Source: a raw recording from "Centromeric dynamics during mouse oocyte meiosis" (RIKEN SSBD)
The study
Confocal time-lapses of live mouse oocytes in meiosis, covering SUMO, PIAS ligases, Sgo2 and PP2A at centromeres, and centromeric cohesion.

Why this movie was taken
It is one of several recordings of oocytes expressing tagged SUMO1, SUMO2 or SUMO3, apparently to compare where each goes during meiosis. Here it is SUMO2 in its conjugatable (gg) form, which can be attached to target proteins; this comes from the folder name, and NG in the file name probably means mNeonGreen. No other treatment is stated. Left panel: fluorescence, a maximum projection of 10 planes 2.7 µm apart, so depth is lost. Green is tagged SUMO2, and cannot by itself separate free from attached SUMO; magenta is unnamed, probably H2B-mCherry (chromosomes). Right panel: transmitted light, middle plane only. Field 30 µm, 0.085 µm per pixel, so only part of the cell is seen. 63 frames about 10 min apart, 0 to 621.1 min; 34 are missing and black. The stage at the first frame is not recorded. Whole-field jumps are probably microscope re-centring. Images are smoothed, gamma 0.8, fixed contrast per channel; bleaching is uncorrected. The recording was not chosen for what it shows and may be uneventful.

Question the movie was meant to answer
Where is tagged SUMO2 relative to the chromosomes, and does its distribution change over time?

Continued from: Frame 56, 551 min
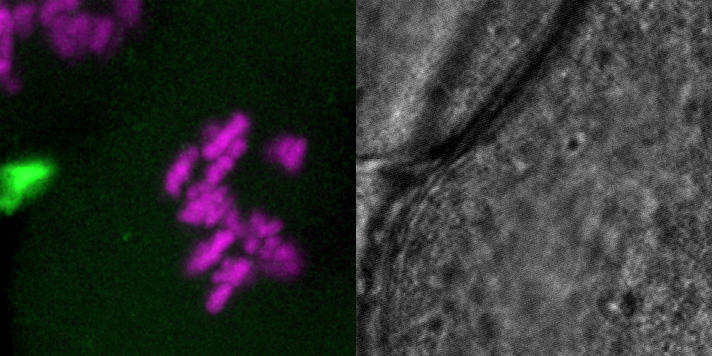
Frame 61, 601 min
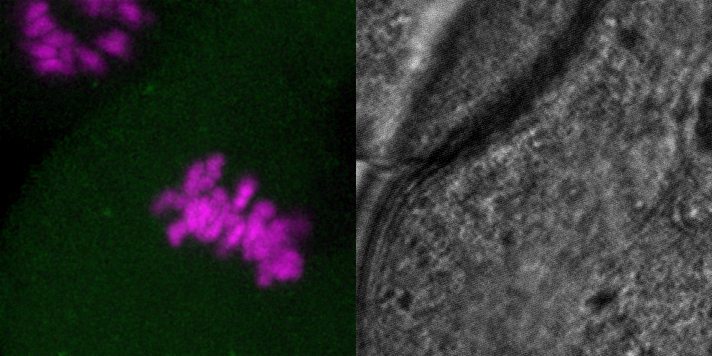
The oocyte is assembling its metaphase II plate. By 591 min its retained chromosomes had closed into a band about 14 by 5 µm, absorbing the outlying one, and many rods lay roughly across the band, as expected if sister chromatids face opposite poles along a spindle axis. At 601 several rods jut out and the band is nearer 7 µm wide, so congression is incomplete or the spindle has tilted. This recovery argues against the faulty assembly raised at 541 min. In other mouse oocytes, metaphase II arrest follows.

The SUMO2 body was dimmer and rounder, with a diffuse halo, by 591 and is absent at 601. Its expected position should still be in view, so it probably dispersed, although it could have left the imaged depth. Midbody disassembly, deSUMOylation or a dissolving aggregate could explain this; bleaching alone would not so abruptly.

Polar-body chromosomes remain condensed, now in a partial ring. SUMO2 stays diffuse in the oocyte, without detectable foci on either set.

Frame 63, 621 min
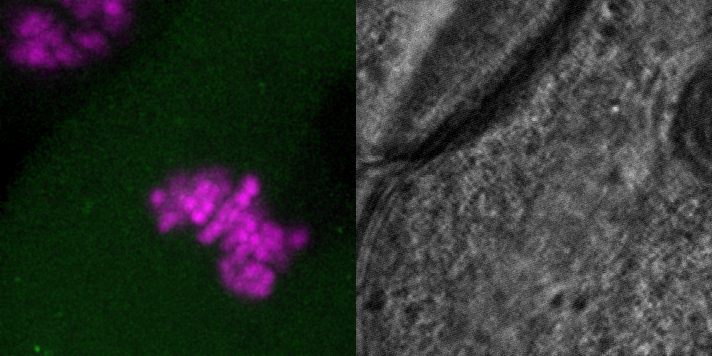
The oocyte still holds its chromosomes in a loose second-division plate, which has not tightened over these 20 minutes. The set spans about 14 µm as before, but is now bent, with one end broadened to roughly 8 µm. Rods that jutted from the other end have merged into its outline, while a rounded cluster has formed at the broad end and one chromosome protrudes there. Two central rods now align almost end to end across the band. Spindle twisting or tilt, or continuing attachment adjustment, could explain this, so late prometaphase II remains possible. No sister separation is evident.

Polar-body chromatin has lost its clear ring and looks blurrier, suggesting clumping, though depth change could contribute.

The SUMO2 body has not returned, modestly supporting dispersal. SUMO2 remains diffuse, with only small cytoplasmic specks away from chromosomes, and the second-division chromosomes are no brighter than the cytoplasm around them. The chromosomal SUMO2 seen in early prometaphase I and again around anaphase I is therefore not detected here, and neither episode could be assigned to centromeres. The cytoplasm is now much brighter than early in meiosis I, so weak enrichment could be hidden.

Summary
Meiosis halves the chromosome number by separating homologues, then holding sister chromatids together for a second division. At 0 min the oocyte was in prophase I, with tagged SUMO2 filling its intact germinal vesicle. By 10 min the envelope had broken down, the chromosomes (probable H2B marker) had condensed and SUMO2 had largely left the nuclear space, although a possible unrecorded pause makes that speed uncertain. About 20 bivalents spread into a ring by 70–120 min, probably around a growing spindle, and kept changing places while the group narrowed from 22 to about 15 µm by 351 min, then widened slightly. Between 381 and 441 min the bivalents split into roughly 35–37 bodies, and at 451 about 20 rods were in view, probably one segregated set. By 541 min chromatin lay outside the oocyte, probably in the first polar body. The retained chromosomes scattered, regrouped and formed a loose second-division plate by 591–621 min. No sister separation was visible.

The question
The movie answers this: SUMO2 changes place with the stage of meiosis. It is nuclear at 0 min. A weak pool then stays on chromatin, in patches at 10 min and on most chromosomes at 30–40, and is almost gone from them by 70. From 70 to 441 min a faint, diffuse pool fills the spindle region, brighter than the nearby cytoplasm, with little or no signal on bivalents until about 381. SUMO2 then returns to the chromosomes, faintly at 381–441 and clearly at 451–511, and is no longer detectable on them from 541. A bright body near the probable polar-body boundary is partly visible at 501, clear at 541–551, fading at 591 and absent at 601.

Centromeres are unmarked, so neither chromosomal episode can be called centromeric. Thirty-four frames are missing, including those around homologue separation; free and attached SUMO2 cannot be distinguished; and the spindle-region pool could reflect space free of organelles instead of binding.

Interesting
1. SUMO2 returned to the chromosomes around anaphase I and left by prometaphase II. New SUMO attachment, or binding to proteins loaded at anaphase, could explain it. I am confident of the signal, which also appears in sister recordings, where some shows as distinct spots, but not of its site. Co-imaging a centromere marker, with non-conjugatable SUMO2 as control, would test this.

2. The transient SUMO2 body tapered into the oocyte beside the polar body, and a similar body lay between the two chromosome sets in a sister recording. It is probably midbody or central-spindle material; SUMO is known on the central spindle of worm oocytes [PMC6679583]. Co-imaging tubulin and a midbody marker would test this.

3. Cytoplasmic SUMO2 brightened through the recording, from almost nothing at 10 min to its highest level at 591–621, the reverse of bleaching. Continued translation of the tagged protein is the likeliest cause; release from targets or imaging depth could add to it. Confidence is moderate. Whole-oocyte intensity measurements, with translation blocked after envelope breakdown, would help.

